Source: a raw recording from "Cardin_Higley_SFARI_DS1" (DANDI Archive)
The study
MeCP2 regulates gene expression; its loss causes Rett syndrome and its excess causes MECP2 duplication syndrome. The collection was made to compare large-scale neocortical activity in awake, head-fixed control, MeCP2 knock-down and MeCP2 overexpression mice.

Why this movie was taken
It is one of many recordings, not chosen for what it shows. Male mouse 112, CRISPR MeCP2 knock-down; no stimulus listed. Dorsal neocortex, both hemispheres from above, possibly rotated or mirrored. GCaMP (470 nm excitation) brightens with pooled neural activity, each pixel mixing many cells; the authors corrected for blood flow. Left: fluorescence, fixed contrast, gamma 0.7. Right: dF/F against each pixel's clip mean, -3.1% (black) to +6.7% (white), smoothed, with dim and noisy pixels damped. Changes along the midline and rear veins are likely residual blood signal; mottling is noise. The clip covers 0 to 59.7 s in 200 frames, about 0.3 s apart, each averaging 3 raw frames; every 4th image line was used, then interpolated. No motion or bleaching correction was added. Scale not recorded. Wheel speed: 0 until about 50 s, then rising to about 43 cm/s by the end; face movement is also higher from about 50 s.

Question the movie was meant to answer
Does the cortical signal change during the clip, where and when, and does any change accompany the recorded running and face movement?

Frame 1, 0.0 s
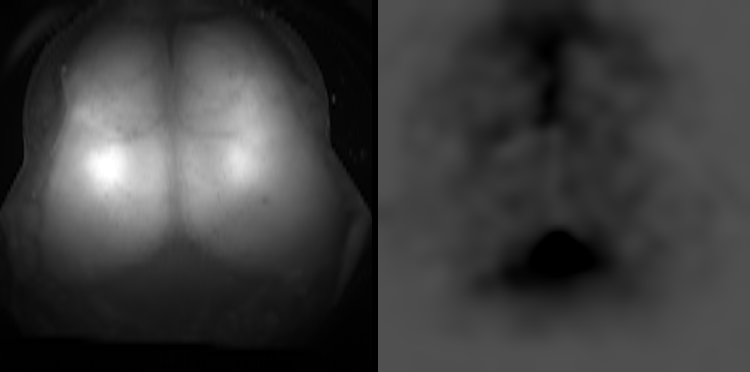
The two neocortical hemispheres of an awake, head-fixed mouse lie side by side here, parted by the midline where the superior sagittal sinus runs. When cortical neurons fire, calcium enters through voltage-gated and synaptic channels and GCaMP brightens. Each pixel pools many cell bodies, dendrites and axons, so the signal reports population activity, smoothed by the sensor's slow decay. Thalamic input and long-range cortical connections, including callosal axons, normally coordinate areas within and between hemispheres. In other awake mice, arousal and movement bring in neuromodulators such as acetylcholine and noradrenaline, which shift activity across much of the cortex. MeCP2, a chromatin protein that tunes neuronal gene expression, is knocked down in this mouse. The clip can test how its cortex behaves from rest into running, but not, without a control, what the knock-down changed.

The mouse is still, with wheel speed zero, and the cortex is quiet: both hemispheres sit weakly and fairly evenly below their clip mean, with no distinct active area. The bright patch in each hemisphere's raw fluorescence has no matching dF/F peak, so it probably reflects GCaMP expression or illumination. The strongest decreases follow the anterior midline and rear venous region, and probably represent residual blood signal.

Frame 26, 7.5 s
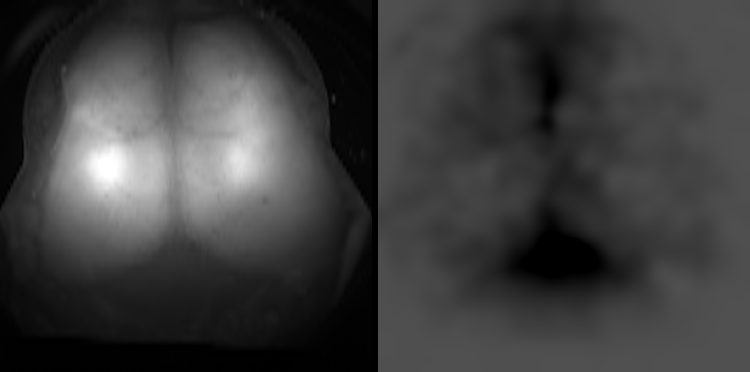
The cortex is already fluctuating as a whole while the mouse sits still. Both hemispheres fall together to about 1.8% below their clip mean at 0.6 s, recover to about 0.8% below by 1.5 s, drop to 2% below at 1.8 s and return almost to the mean at 4.2 to 4.5 s. They then dip and recover once more before ending about 0.9% below it. No area becomes focally active, but at 4.2 s lateral cortex on both sides rises slightly above the mean while medial areas stay at or below it. Shared thalamic, callosal or neuromodulatory drive probably raises and lowers population firing across areas, too weakly here to build a surge.

The rear venous decrease broadly moves with these swings: it spreads when the cortex is low, nearly vanishes at 1.2 s as the cortex recovers, returns by 1.5 to 1.8 s and spreads again by 7.5 s. Changing blood volume or oxygenation that the correction did not fully remove may therefore add to the cortical swings, so not all of them need be changes in firing.

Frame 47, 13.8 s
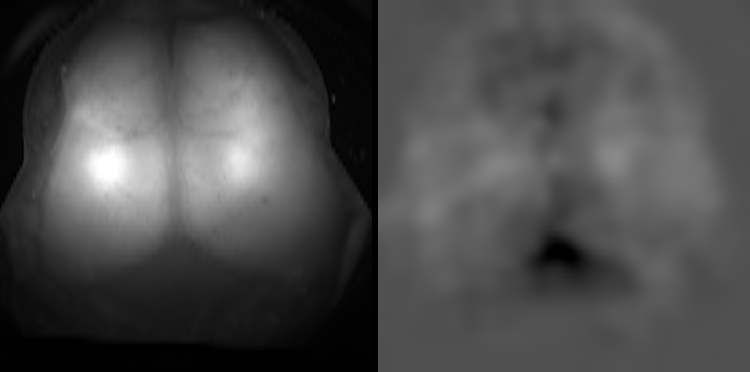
The resting cortex keeps fluctuating as a whole, with both hemispheres moving together although the wheel is still. From near its clip mean at 9.3 to 9.6 s, dF/F falls to almost 2% below it by 11.1 to 11.7 s, regains about half of this by 12.3 s and reaches the mean by 13.2 s. After a slight dip it rises to about 0.7% above the mean at 13.8 s, mainly in middle and lateral cortex, with small, roughly mirrored peaks either side of the midline; anterior medial cortex stays lower. The rise probably reflects spontaneous population activity, since callosal axons and shared thalamic or neuromodulatory input can synchronise the hemispheres without running. The dip could be a shared lull in firing.

The venous decrease deepens and shrinks along with the cortex. Residual blood signal may therefore contribute to the global swing, although the rise's peaks away from the large veins favour some neural component. The rise appears only at the end of this interval, so its persistence is untested.

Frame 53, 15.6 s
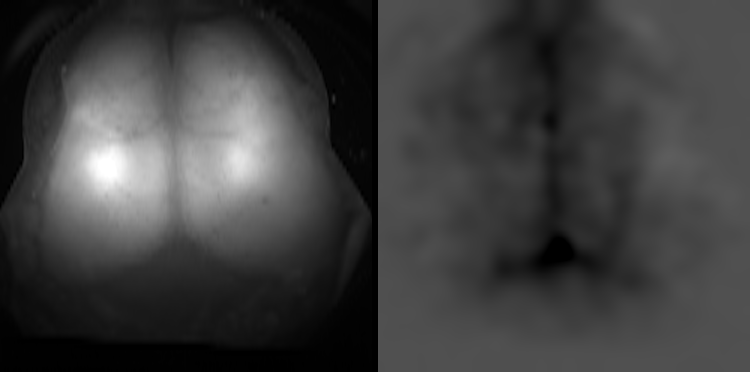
The resting cortex completes a brief, bilateral surge and then drops below its clip mean, all with the wheel still. At 14.1 s the paired peaks strengthen at nearly mirrored sites in middle cortex, perhaps medial somatosensory or parietal areas. By 14.4 s the rise includes anterior and posterior cortex and the peaks blend into it. The signal then fades first near the midline, lingering in lateral and anterolateral cortex until about 15.0 s, before falling to or below the mean across much of both hemispheres by 15.6 s. This order fits synchronised spontaneous firing that starts locally and recruits other areas through cortical or thalamic connections, followed by a lull as GCaMP decays.

The rear venous decrease vanishes at the height of the surge and returns strongly, with the anterior midline, by 15.6 s. Activity-driven vessel dilation could contribute to this late fall, since extra haemoglobin absorbs light, so not all of it need be reduced firing.

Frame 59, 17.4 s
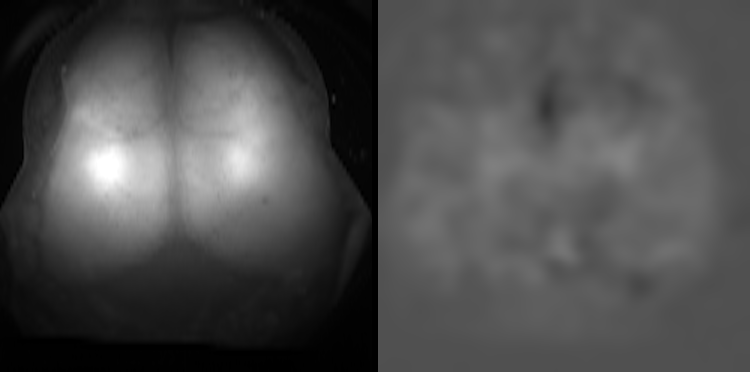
The cortex passes through its lull and begins to rise again in both hemispheres, with the wheel still. The decrease deepens and spreads at 15.9 to 16.2 s, eases by 16.5 s, and dF/F returns toward the mean in lateral and middle cortex before exceeding it modestly across most of both hemispheres at 17.4 s. The strongest patches lie in middle cortex near the sites of the last surge, clearer in one hemisphere, so shared input is probably raising firing there again. This rise is weaker than the surge about 3 s earlier, and only one frame shows it.

The trough, 1.5 to 2 s after that surge, suits delayed vessel dilation as well as reduced firing. However, the rear venous decrease balloons into adjoining posterior medial cortex at 16.8 s, while lateral cortex stays nearer the mean, and shrinks within 0.3 s. That is fast for dilation; breathing or heartbeat pulsation, or slight brain movement, is more likely there.

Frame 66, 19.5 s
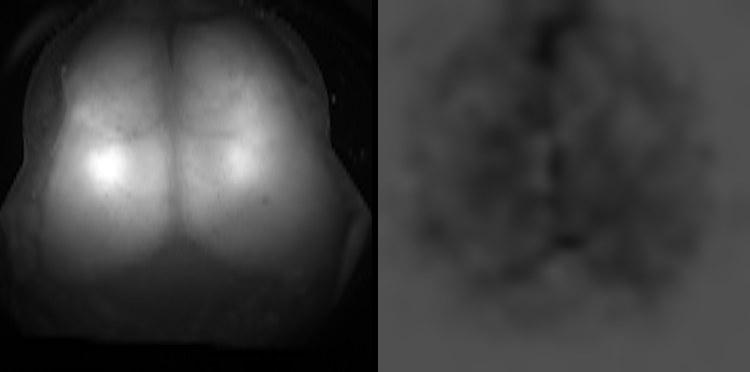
The resting cortex slides from its weak rise into another bilateral lull, with the wheel still. The patches in middle cortex fade by 17.7 s without building into a surge. By 18.0 s middle and posterior medial cortex are back near the mean, with patches slightly below it on both sides, while frontal and lateral cortex stay above it. At 18.6 to 18.9 s the deepest dips form a roughly mirrored pair in middle cortex, near where the earlier surge began, and by 19.5 s nearly all of both hemispheres is about 1% low. Shared loss of drive probably quiets these areas first, but dilation of local vessels after the activity could produce the same order.

This trough comes about 3.5 s after the last, hinting at a slow rhythm, though two cycles cannot establish one. The rear venous region is raised until 18.9 s, then reverses within 0.3 s while the cortex is already falling, which again suggests residual blood signal or slight movement there rather than firing.

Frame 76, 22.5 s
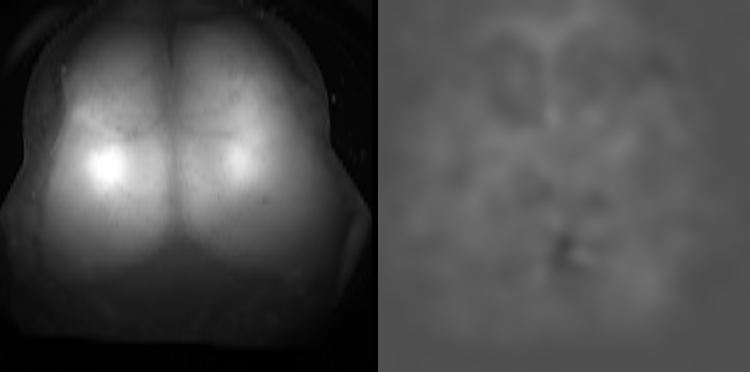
The resting cortex stays in its lull for about another 2 s, then rises in both hemispheres by 22.5 s while the wheel remains still. Before that rise, middle cortex still holds a roughly mirrored pair of dips at 21.9 s, when frontal cortex is already nearer the mean. Middle cortex swings more than other areas in both directions, so these dips need not mean that its drive returns late. The new rise is modest and diffuse, without the paired peaks of the 14 s surge, and two medial frontal areas lag near the mean. The midline between them brightens too, so falling blood volume may add to any increase in firing. This longer lull weakens the regular rhythm of about 3.5 s suggested earlier.

At 20.4 s the anterior midline and rear venous region darken sharply, along with the cortical rim, while middle cortex barely changes. By 20.7 s, however, middle cortex also reaches its lowest level of the lull, and all of these regions largely recover by 21.6 s. The first step favours a pulse of residual blood signal near the veins; the deeper cortical fall that follows could be added absorption by blood, reduced firing or both.

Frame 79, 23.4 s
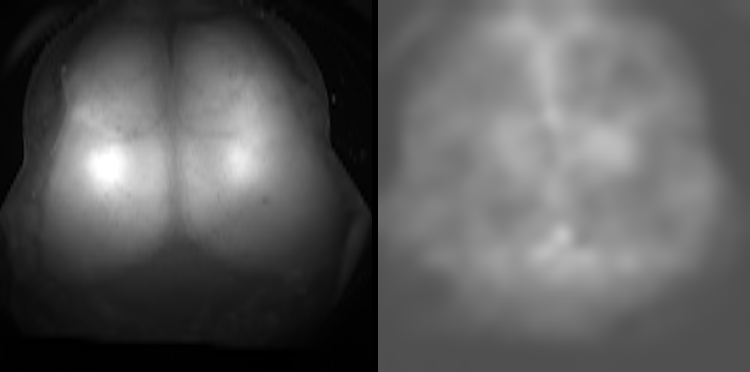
The resting cortex builds its diffuse rise into another bilateral surge, with the wheel still. Activity is uneven at 22.8 s, strongest beside the midline in one hemisphere, but by 23.1 s a roughly mirrored pair of peaks stands out in middle cortex, near where the 14 s surge began, while frontal cortex rises later. By 23.4 s dF/F is raised by more than 2% on average across both hemispheres, and the peak is stronger on the side with the dimmer raw-fluorescence patch. Middle areas therefore probably fire together again under shared thalamic or callosal drive and lead the wider rise. Recorded face movement is slightly higher in these two seconds than in any earlier ones, so small facial movements or a brief rise in arousal may accompany the surge even though the mouse is not running.

The rear venous region flickers, partly bright at 22.8 s and darker than the cortex around it at 23.1 s, while the paired peaks keep growing, so vessel signal alone does not explain them. Its brightening by 23.4 s, with a bright anterior midline, suggests that blood signal inflates the later, global part. Frontal and posterior medial patches stay lower than the peaks.

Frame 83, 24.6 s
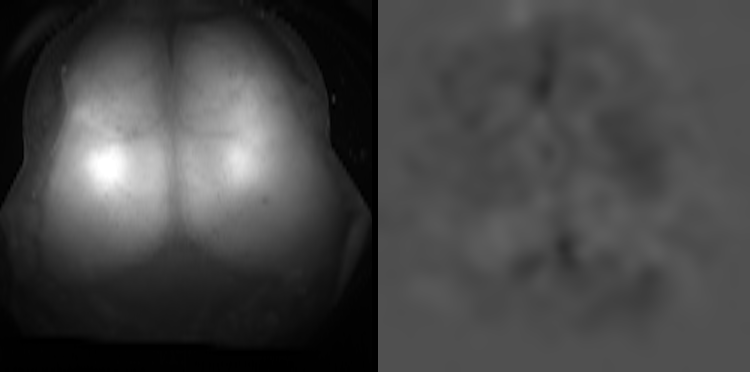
The cortex completes its surge and falls back below its clip mean within about 1 s, with the wheel still. At 23.7 s the paired middle-cortex peaks merge into a rise spanning frontal, lateral and posterior areas of both hemispheres. All of these areas fade together by 24.3 s, and by 24.6 s frontal and middle-lateral cortex are mildly low, while posterior medial cortex stays near the mean. The sequence resembles the 14 s surge: paired middle areas lead, wider cortex joins, then a lull follows. Shared drive probably stops and calcium is pumped out of the neurons, with GCaMP's decay setting much of the fall. The deepest cortical dip lies just lateral to the stronger peak, so vessel dilation there may be starting to contribute.

The rear venous region becomes the brightest site at 23.7 s, stays bright at 24.0 s as cortex fades, then darkens with the anterior midline by 24.6 s. This probably reflects blood signal or slight brain movement, which may also exaggerate the cortical swing.

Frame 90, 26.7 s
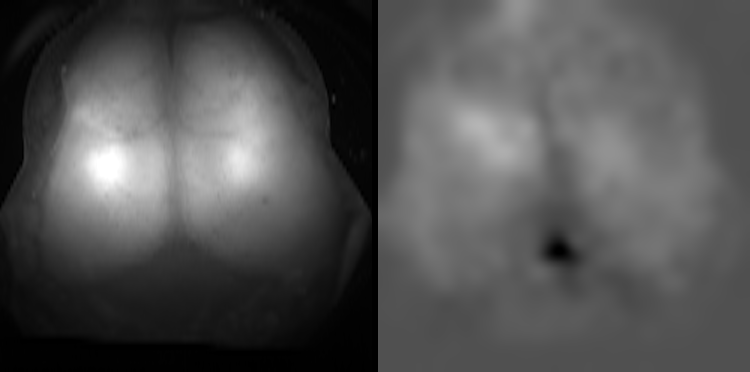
The cortex sinks further into its lull, then breaks abruptly into a third surge with the wheel still. Both hemispheres stay mildly below their clip mean through 26.1 s, then rise almost everywhere by 26.4 s. The areas start together within one 0.3 s step, but an oblique band of middle cortex in one hemisphere rises most, reaching from near the midline outward and forward. By 26.7 s this band is the strongest site, at nearly 4%, with a weaker, broader counterpart across the midline. Shared thalamic or callosal drive probably recruits both sides again, but the stronger side is now the one with the brighter raw-fluorescence patch, opposite to the 23 s surge, so the dominant hemisphere is not fixed.

The rear venous decrease deepens from 24.9 s and extends along the midline by 26.1 s, about 2.5 s after the last surge, which suits drainage of activity-evoked blood flow. It nearly vanishes at 26.4 s, then returns at 26.7 s while the cortex keeps rising, so residual blood signal or slight movement cannot easily explain the whole surge.

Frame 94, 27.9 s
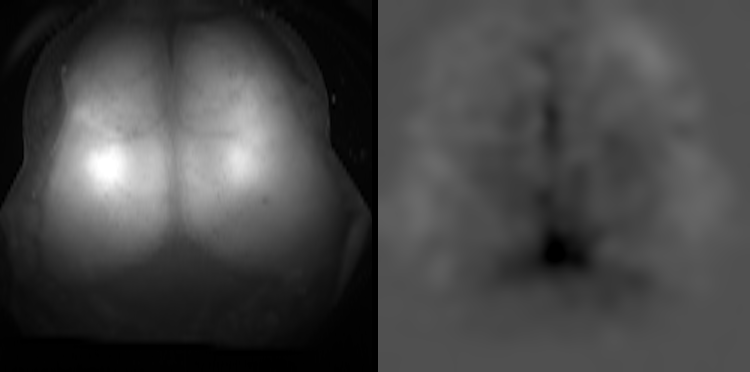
The cortex finishes its third surge and slides into another lull, with the wheel still. At 27.0 s the strong band in middle cortex persists while its counterpart across the midline becomes more distinct and the rise extends into posterior cortex. Both sides began rising within the same 0.3 s step, so shared input probably drives them together, with callosal axons perhaps helping the weaker side build to its peak. The peaks dissolve by 27.3 s into a modest, even elevation. Medial and middle cortex then fall toward the mean by 27.6 s and below it by 27.9 s, while lateral cortex, and frontolateral cortex in one hemisphere, stay mildly raised. The areas that rose most thus fall lowest first, as after the 14 s surge, through fading drive, early local vessel dilation, or both.

The rear venous decrease shrinks at 27.0 s but never reverses, so this surge has less sign of vessel-related inflation than the 23 s one. By 27.9 s it spreads along the posterior margin and anterior midline, which probably reflects blood signal and may deepen the medial fall.

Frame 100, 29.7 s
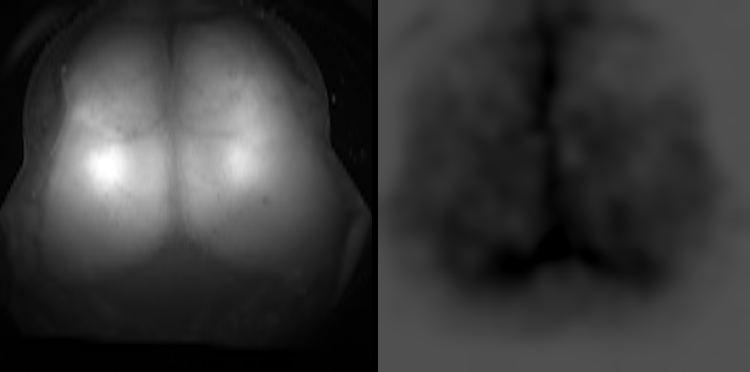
The cortex drops in two steps into a broad bilateral trough, with the wheel still. Middle and medial areas sink first, by 28.2 s, while frontal and lateral cortex stay near the mean. A brief partial recovery at 28.8 s fails to become a surge, and from 29.1 to 29.7 s nearly all of both hemispheres falls, posterior and lateral cortex furthest and frontal cortex least. Lateral cortex, which stayed raised as the third surge ended, now falls with the rest. This global, roughly symmetrical fall suits a shared loss of excitatory drive, with GCaMP dimming as neurons clear calcium.

Firing is probably not the whole cause. The decrease is deepest along the midline and posterior margin, where large veins run, and comes nearly 3 s after the surge, so residual absorption by blood likely adds to it. The rear venous decrease is nevertheless weak at 29.4 s while the cortex is already falling, so the two do not track each other exactly.

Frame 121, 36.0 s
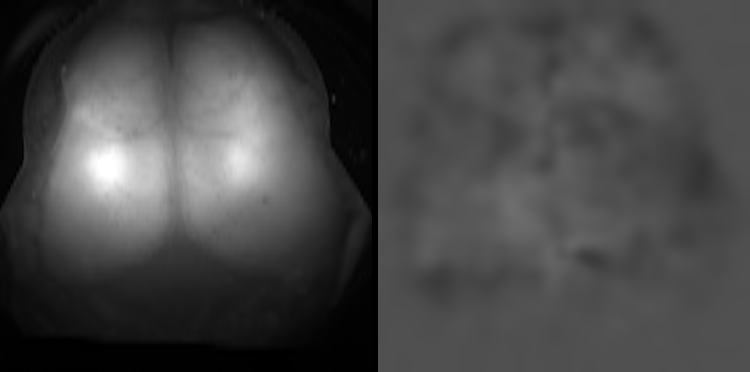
The cortex passes through its deepest trough so far, then returns to about its clip mean by 36.0 s, with the wheel still. dF/F falls to about 2.2% below the mean across both hemispheres at 30.6 to 31.2 s, lifts partly at 31.8 s and again at 33.6 s, sinks back to the same depth at 34.5 s and then lifts almost everywhere. No surge interrupts it, so the shared drive behind the earlier surges is probably weak here. Recorded face movement is also lower than during those surges, which suits a low-arousal state.

At 30.6 s the midline and rear venous decrease spreads into posterior medial cortex, which suggests that blood absorption deepens the trough. At 33.0 s that decrease shrinks for a moment, yet middle cortex remains low, with a roughly mirrored pair of small dips, so reduced firing probably sustains part of the lull.

The recovery is diffuse: posterior medial cortex, more in one hemisphere, and frontal patches exceed the mean, while parts of middle and lateral cortex lag. It may be the start of another rise, but only one frame shows it.

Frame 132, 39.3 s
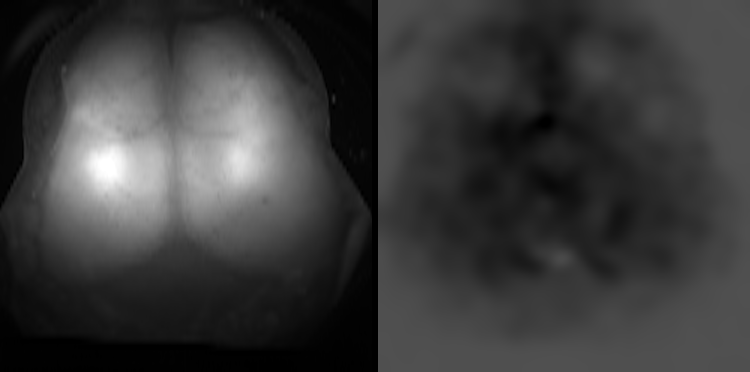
The cortex fails to turn its recovery into a surge and sinks into another bilateral trough, with the wheel still; the possible rise at 36.0 s thus came to nothing. At 36.6 s posterior medial cortex is still mildly raised, beside a bright rear venous region, and by 37.2 s middle and lateral areas of both hemispheres have dropped. They recover slightly by 38.1 s, then nearly all cortex falls by 38.7 s. By 39.3 s middle and medial areas are lowest, while a frontal patch in each hemisphere stays nearer the mean.

Shared excitatory drive is probably withdrawn, most strongly from the middle areas that rose most in earlier surges. Recorded face movement reaches its lowest level in the last part of this fall, which suits waning arousal. No surge is seen before this fall, so dilation triggered by one is a less ready explanation, though slow spontaneous vessel dilation, known in other awake mice, could contribute.

The rear venous region is brighter than the cortex from 36.6 to 37.2 s, as the cortex slips below its mean, so the two are not simply copies of one blood signal. The dark anterior midline at 39.3 s, however, suggests that blood absorption deepens the medial trough.

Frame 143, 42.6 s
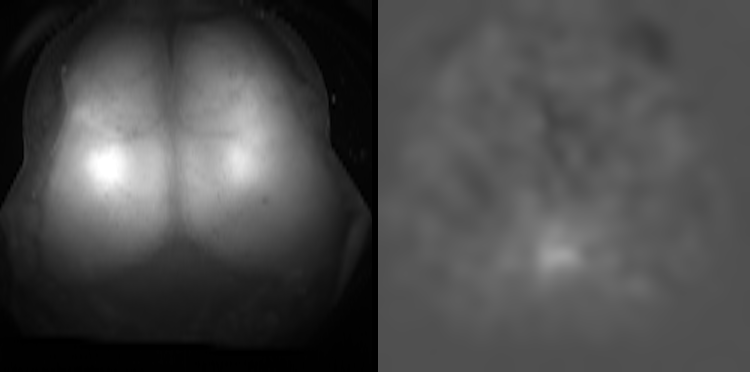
The cortex reaches the bottom of its trough at 40.2 s, about 2% below its clip mean and deepest in medial areas, lifts by almost 1% within 0.3 s and then climbs unevenly to just above the mean by 42.6 s, with the wheel still. Frontal and lateral areas are nearer the mean first, while a roughly mirrored pair of dips lingers in middle cortex at 40.5 to 40.8 s; because middle cortex swings most in both directions, it need not be regaining drive later than the rest. The recovery takes about 2.4 s and ends diffuse, without the paired peaks of the earlier surges. It therefore looks more like returning background firing, falling blood volume, or both, than a synchronised burst.

The rear venous region is the brightest site at 42.0 and 42.6 s, with a halo reaching posterior medial cortex, although it dipped below the mean between them and the rear midline was dark at 41.4 s. These quick reversals probably reflect blood signal or slight brain movement, so the posterior rise is weak evidence of firing. One frontolateral patch stays low without a mirror partner, cause unclear.

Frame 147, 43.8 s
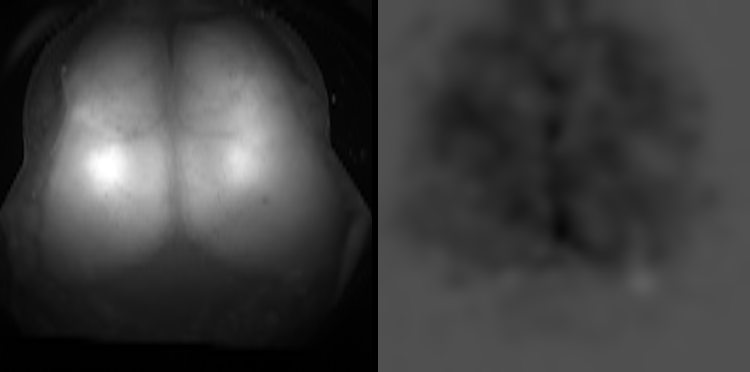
The cortex again fails to build a surge and drops into a bilateral trough, with the wheel still; at about 1.3% below the clip mean it is shallower than the previous two. Frontal and lateral areas stay slightly raised at 42.9 s, but middle cortex already dips on both sides of the midline, and a roughly mirrored pair of dips remains at 43.2 s. Medial and posterior areas sink by 43.5 s, and by 43.8 s nearly all of both hemispheres is low, so shared drive is probably lost in middle areas first and then everywhere. Unlike in the troughs at 29.7 and 39.3 s, frontal cortex falls nearly as far as the rest, with the deepest cortical dip frontolateral in the hemisphere with the brighter raw-fluorescence patch.

The rear venous region is still bright at 43.5 s while cortex falls, then darkens with the whole midline within 0.3 s. Blood signal or slight brain movement therefore probably deepens the final step without explaining its start. The unpaired frontolateral low at 42.6 s had vanished by 42.9 s, so it was probably noise.

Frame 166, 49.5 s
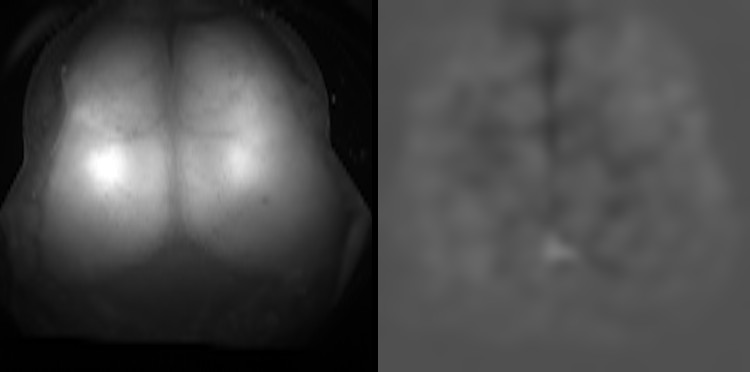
The cortex climbs out of its trough in steps and ends slightly above its clip mean, just before running is recorded. Middle and posterior areas are still 1 to 2% low at 44.7 s, with lateral and frontal cortex less so, and the cortex reaches about its mean by 46.8 s. A shallower dip at 47.1 to 47.7 s includes a roughly mirrored pair in middle cortex, while lateral areas stay near the mean. By 48.6 s frontal and lateral cortex are modestly raised, the cortex slips again at 49.2 s, and at 49.5 s middle cortex still holds low patches on both sides. Shared drive is probably returning weakly and unevenly. These rises, about 0.5% at most, are no larger than earlier resting ones and no surge occurs, so there is no clear sign of a cortical signal preparing the run on the 0.3 s scale of these frames.

The rear venous region stays dark at 46.8 and 48.6 s despite the cortical recovery, then brightens by 49.5 s, so that residual blood signal or movement does not simply set the cortical level.

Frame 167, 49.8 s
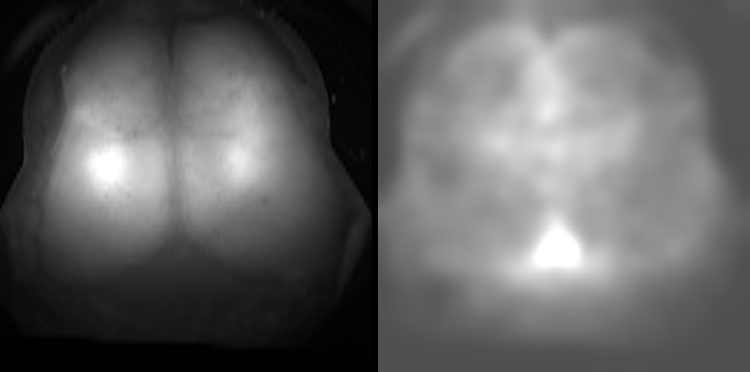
The cortex rises abruptly in both hemispheres within 0.3 s, as running and face movement begin at about 50 s. Nearly all areas now exceed their clip mean, by about 3% on average, close to the peak of the 23 s resting surge. The rise is strongest in a band of middle cortex crossing either side of the midline, with a small peak in the hemisphere with the brighter raw-fluorescence patch and an oblique arm in the other. Parts of middle cortex that were low at 49.5 s are now among the highest. Motor and sensory signals, with arousal-linked acetylcholine and noradrenaline, probably drive this widespread firing; in other mice cholinergic and noradrenergic axons across dorsal cortex become active with whisker movement and walking (PMC10238096). The onset times are too approximate to say whether cortex or movement leads.

The rear venous region rises beyond the display limit, the anterior midline reverses from dark to bright, and tissue behind the neocortex brightens too. In other mice blood volume in the large midline veins drops early in a run (PMC11931294), so blood leaving these vessels probably inflates the signal near the midline. Sideways brain movement is too small here to account for it, though movement in depth is possible. The off-midline peaks are better evidence of firing.

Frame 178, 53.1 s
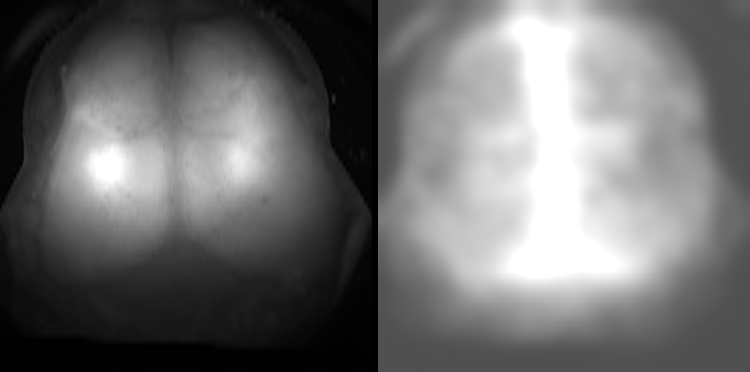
The cortex now holds a raised level for over 3 s as running begins, whereas the resting surges fell into a lull within about 1 s of their peaks. The mean level is almost 4% at 50.1 s, eases to 2.5% at 50.7 s and climbs to its highest yet, about 4.6%, at 53.1 s, so both hemispheres stay above their clip mean throughout. Middle cortex is raised on both sides through most of this, with distinct patches away from the midline at 51.6 to 52.5 s, while lateral cortex rises only about half as much. Continuing motor and sensory drive, with arousal-linked acetylcholine and noradrenaline, probably keeps neurons firing between bursts.

The rear venous signal shrinks sharply at 51.9 s and almost disappears at 52.2 s while the middle patches persist, which supports a neural part. By 53.1 s, however, the whole midline exceeds the display limit along the sagittal sinus, its glow reaching medial cortex. Blood leaving the sinus or over-correction of running-related dilation could cause this, with brain movement in depth a further possibility, so the final cortical rise is probably inflated.

